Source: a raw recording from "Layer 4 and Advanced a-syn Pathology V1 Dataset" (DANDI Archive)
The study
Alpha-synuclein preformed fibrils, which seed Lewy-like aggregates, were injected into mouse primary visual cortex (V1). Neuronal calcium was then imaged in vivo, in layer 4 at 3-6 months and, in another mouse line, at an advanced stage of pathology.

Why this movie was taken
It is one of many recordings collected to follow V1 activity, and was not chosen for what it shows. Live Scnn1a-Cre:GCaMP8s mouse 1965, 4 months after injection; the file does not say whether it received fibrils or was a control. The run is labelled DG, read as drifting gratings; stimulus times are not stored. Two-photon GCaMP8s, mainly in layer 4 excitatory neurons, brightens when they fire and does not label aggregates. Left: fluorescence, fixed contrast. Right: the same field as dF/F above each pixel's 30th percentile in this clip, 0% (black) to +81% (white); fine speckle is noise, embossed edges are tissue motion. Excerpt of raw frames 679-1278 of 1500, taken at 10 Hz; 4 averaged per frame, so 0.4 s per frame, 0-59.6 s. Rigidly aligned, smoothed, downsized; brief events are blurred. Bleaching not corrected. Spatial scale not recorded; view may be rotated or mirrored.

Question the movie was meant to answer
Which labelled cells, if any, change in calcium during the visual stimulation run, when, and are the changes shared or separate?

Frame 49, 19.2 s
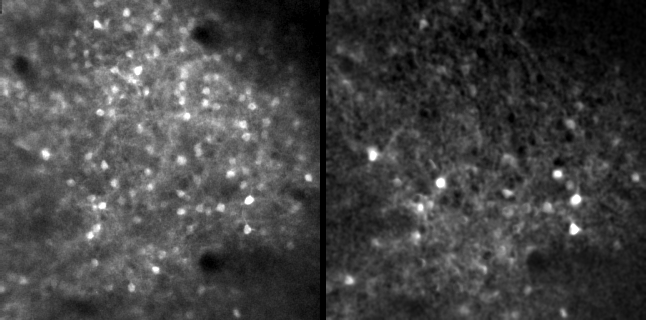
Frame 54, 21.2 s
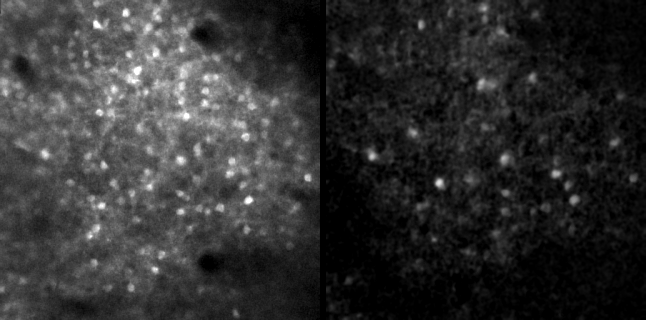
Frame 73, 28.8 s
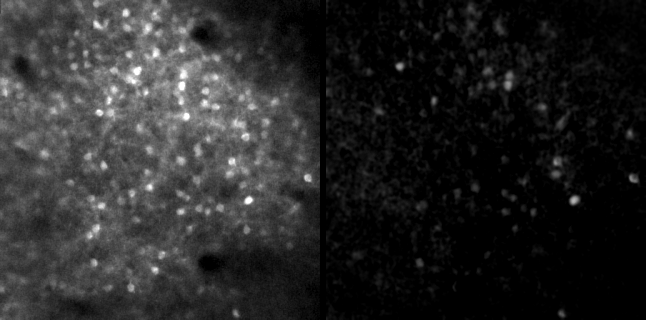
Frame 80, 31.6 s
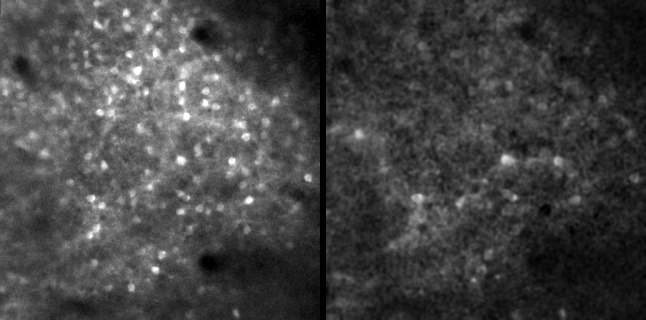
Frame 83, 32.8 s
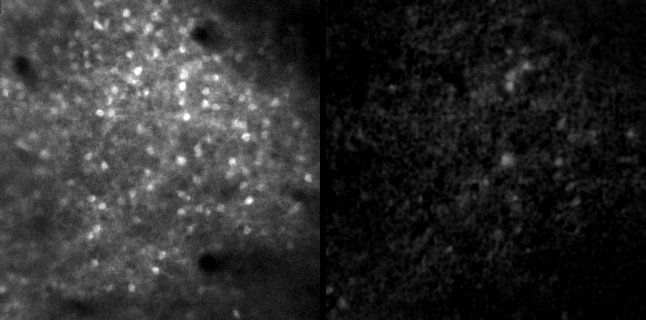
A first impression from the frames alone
The same two distant neurons appear to dominate the field together twice, about 32 s apart. Seen: at 16.8 s the far-edge cell and a bright cell inward of it are the strongest signals on a weak background. At 49.2 s two bright somata at the same field positions again dominate an almost black field. The notes described these episodes separately and did not identify them as one pair. The far-edge cell is also bright at 9.2 s without an equally bright partner, so the two are not simply one cell with its haze. Inference: the gap of about 32.4 s is close to eight of the 4 s swings, so a repeated grating that both cells prefer is plausible, as is a recurrent ensemble. Chance is possible because the match was found by eye among many cells.

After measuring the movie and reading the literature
Two distant neurons light up together, twice
In a mouse's visual cortex the same two well-separated neurons (and more weakly a third) switched on together twice, 32 seconds apart and at the same point of a 4-second rhythm; a shared preference for a repeated visual stimulus would explain this, but two events are too few to exclude chance.

Two limits come first. Whether these cells prefer the same grating cannot be tested, because stimulus times are not stored and the clip holds 600 of 1500 frames. The nearest available test, whether cells in general repeat after 32 s, was not significant.

What is seen is solid. In all six frames checked, the same two somata are the brightest in the field, around 16.8 and 49 s. Their event images match between the two times (r = 0.96 and 0.92), frame shifts are negligible, and the surrounding neuropil stays flat. Both step up within one 0.4-s frame each time, so the gap between onsets is 32.0 s. The joint events are 2 of 4 detected onsets of the edge cell and 2 of 3 of the inward cell. They are not an exclusive pair: a third, weaker soma joins both times, and each cell also fires without the other. The edge cell is clipped, so its equal peaks are not evidence. Averaging, display and dF/F could not create the cells, but averaging hides short lags, and a short excerpt can make two coincidences look special.

Why they coincide is untested. The field has a 4-s rhythm. Counted from run start it peaks at the same point of a 40-frame cycle here and in one of two other recordings of this mouse, so it is probably the stimulus clock. The joint events begin at the same phase, just after multiples 21 and 29 of 40 raw frames. Eight directions in fixed order would give this, and those would be the only two presentations inside the clip. The cycles halfway between drew almost no response.

Against this, permuting cycles gives two coincidences of these two cells with p = 0.058 even before allowing for their being chosen by eye. Across all cells, 32-s repeats number 9 against 5.4 expected (p = 0.08-0.13), and none of five other movies shows an excess. The two cycles match only weakly across the field (rank 5 or 11 of 91). A similarity measure that favoured 32 s did so in the spontaneous movie too and was discarded. Strong pairs like this arise in 8-28% of shifted data, or 91% at a laxer threshold. The trio has p = 0.003, but was noticed afterwards, and some such trio occurs in 75% of surrogates.

I commit to shared stimulus preference at about 45%, with chance close behind at 38%. Repeated gratings and pairwise correlations in V1 are well studied (PMC4040453), as are recurring groups (PMC8376248). Only these particular cells are new. Nothing here bears on fibrils.

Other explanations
Chance match picked by eye, about 38%. For: p = 0.058 uncorrected for A-B; at least one strong-event pair like it in 28% (threshold 0.4) or 8% (0.5) of shifted surrogates, 91% at 0.35; two events only. Against: same onset frame twice; third cell joins both (p = 0.003, but post hoc and uncorrected; at least one such triple occurs in 75% of surrogates). || Recurrent local ensemble not tied to stimulus identity, about 9%. For: trio co-active twice, and 35 triples with shared onsets in the field against 1.6 in surrogates, though stimulus drive or field-wide waves would also give that. Against: same cycle phase both times; no spontaneous run of this field. || Arousal, movement or eye movement, about 6%. For: would give sparse joint events; behaviour not recorded here. Against: no field surge at 16.4 or 48.4 s. || Artefact, under 2%. Against: sharp somata 64 px apart, no duplicate frames, solo events, tiny shifts. Averaging of 4 raw frames cannot create the cells but hides any lag under 0.4 s; the display ceiling equalises A's peaks; percentile dF/F does not create them, as they are visible in raw fluorescence; the 600-of-1500-frame excerpt can make a two-event coincidence look special. || Fibril effect: untested, injection unknown.

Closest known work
Nearest: PMC4040453 (opened, passages only): mouse V1 two-photon imaging, 8 drifting-grating directions x 10 repeats, pairwise signal and noise correlations. Same: pairs of V1 cells compared over repeated gratings. Differs: anaesthetised wild-type mice, another dye, known stimulus times. PMC8376248 (opened, passages): recurring coactive groups in layer 2/3 visual cortex, grating-evoked and spontaneous, tested against shuffles; differs in layer, many repeats, no fibrils. PMC8643497 (opened, passages): striatal fibril seeding raises pairwise correlation in S1 during whisking, not when stationary; differs in area and in having controls. PMC6971207 (opened, passages): Scnn1a layer 4 calcium responses to gratings; same cell class, different question. Left as new: only these particular cells, nothing general.

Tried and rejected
Cycle-by-cycle population similarity at 32 s: p = 0.01 here but positive in all six movies, including the spontaneous one (p = 0.002), so an effect of quadratic detrending; discarded. Same-cell residual autocorrelation: nothing special at 32 s (-0.033). Same-cell onset repeats at 32 s: 9 against 5.4 expected, p = 0.084 with cycles permuted per cell, 0.126 with one order for all cells, 0.42 corrected over lags; other five movies p = 0.43 to 1.0. Joint-pair lags: 11 in the 32-s bin but 21 in the 12-s bin. Trial-based count making A-B the only pair sharing two trials: its phase was set from this pair, and shifted data give such a pair by chance, so it was replaced by phase-free onset detection. Excess of joint onsets (56 pairs against 18): largely from weaker events; at strong thresholds (0.35-0.5) no significant excess (P 0.38, 0.28, 0.08). Finding the pair in other same-mouse movies: failed, different fields.

